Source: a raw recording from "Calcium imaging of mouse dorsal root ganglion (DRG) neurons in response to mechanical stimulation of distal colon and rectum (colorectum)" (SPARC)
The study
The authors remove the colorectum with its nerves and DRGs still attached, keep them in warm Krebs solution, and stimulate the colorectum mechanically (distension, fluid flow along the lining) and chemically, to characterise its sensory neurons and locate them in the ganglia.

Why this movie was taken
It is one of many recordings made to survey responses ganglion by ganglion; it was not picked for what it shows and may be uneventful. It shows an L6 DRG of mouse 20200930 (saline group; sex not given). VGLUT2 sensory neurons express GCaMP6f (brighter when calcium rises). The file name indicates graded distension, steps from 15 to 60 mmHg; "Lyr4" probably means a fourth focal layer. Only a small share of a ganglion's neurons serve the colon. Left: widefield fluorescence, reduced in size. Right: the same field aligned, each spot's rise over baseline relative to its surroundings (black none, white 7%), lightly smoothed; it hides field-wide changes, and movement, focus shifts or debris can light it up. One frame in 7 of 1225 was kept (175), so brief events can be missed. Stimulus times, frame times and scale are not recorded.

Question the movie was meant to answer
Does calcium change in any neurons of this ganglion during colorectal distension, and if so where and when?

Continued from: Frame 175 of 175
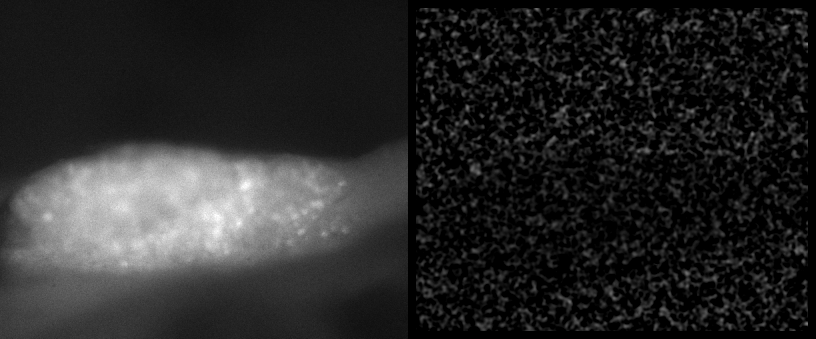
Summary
This L6 DRG holds the cell bodies of sensory neurons, a few of which probably serve the colorectum. Stretch-evoked spikes that invade a soma would open voltage-gated calcium channels and brighten GCaMP6f.

One VGLUT2 neuron, near where the ganglion begins to taper, responded clearly. Its calcium rose from frame 3, held about 9 to 14% above rest from frame 7 to 23, and fell to about 1% by frame 31. A weaker rise peaked near 5% at frame 34 and cleared by about frame 39. The compact plateau and quicker fall probably reflect repeated firing that stopped, then a short second burst.

The ganglion itself moved in four regular, growing steps (frames 8 to 31, 40 to 64, 73 to 96 and 105 to 129), by about 1, 1.6, 2.5 and 4% of its length, returning to rest between them. These probably mark the graded distensions, pulling through the nerve. Signals along the margins, two spots near the taper and several weak patches followed the steps. A second neuron, near the upper edge of the broad end, probably began a calcium rise from about frame 170.

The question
Calcium clearly changed in one neuron, beside a bright soma near the start of the taper, at frames 3 to 31 and 33 to 38, and probably in a second at the very end. No convincing response to the presumed distension steps was found, though weak, deep or brief responses could be missed, especially during the largest step.

The pressure was not recorded, but the four displacements serve as a likely stand-in: they are evenly spaced, they grow, and two other focal layers of this ganglion show the same schedule. If the recording lasts 30 to 35 s, each hold is 4 to 5 s, close to the 5-s steps at 15 to 60 mmHg used in this kind of preparation (PMC6513768). Against that schedule, the responder rose about five frames before the first step, fell while it was still held, and stayed silent in the three larger ones. Distension-sensitive afferents in that study kept responding at higher pressures, so distension is an unlikely cause of the long rise. Spontaneous firing or input from another organ fits better; colorectal identity cannot be assigned.

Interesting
1. The responder's second, weaker rise began just as the first displacement was released (frames 32 to 34). It could be an off-response to unloading, but none followed the other three releases, so a chance bout is at least as likely; my confidence is low. Repeating the lowest step many times with pressure recorded would test it.

2. A weak patch below the upper margin of the broad part rose in the second, third and fourth steps and faded after each. It could be a deep neuron with a higher threshold, or tissue moving through focus. I favour displacement, with low confidence. In another focal layer of this ganglion, one compact soma brightened in the third and fourth steps and largely recovered between them, so step-locked responses do occur here. Imaging the patch at its own depth, with colorectal neurons retrogradely labelled, would decide.

3. A soma-sized patch near the upper edge of the broad end climbed by about 2.5% over the last six frames while the tissue was still. I am moderately sure that it is a calcium rise, probably unrelated to distension because it began about 40 frames after the last step. A longer, full-rate recording would show whether it peaks and recurs.

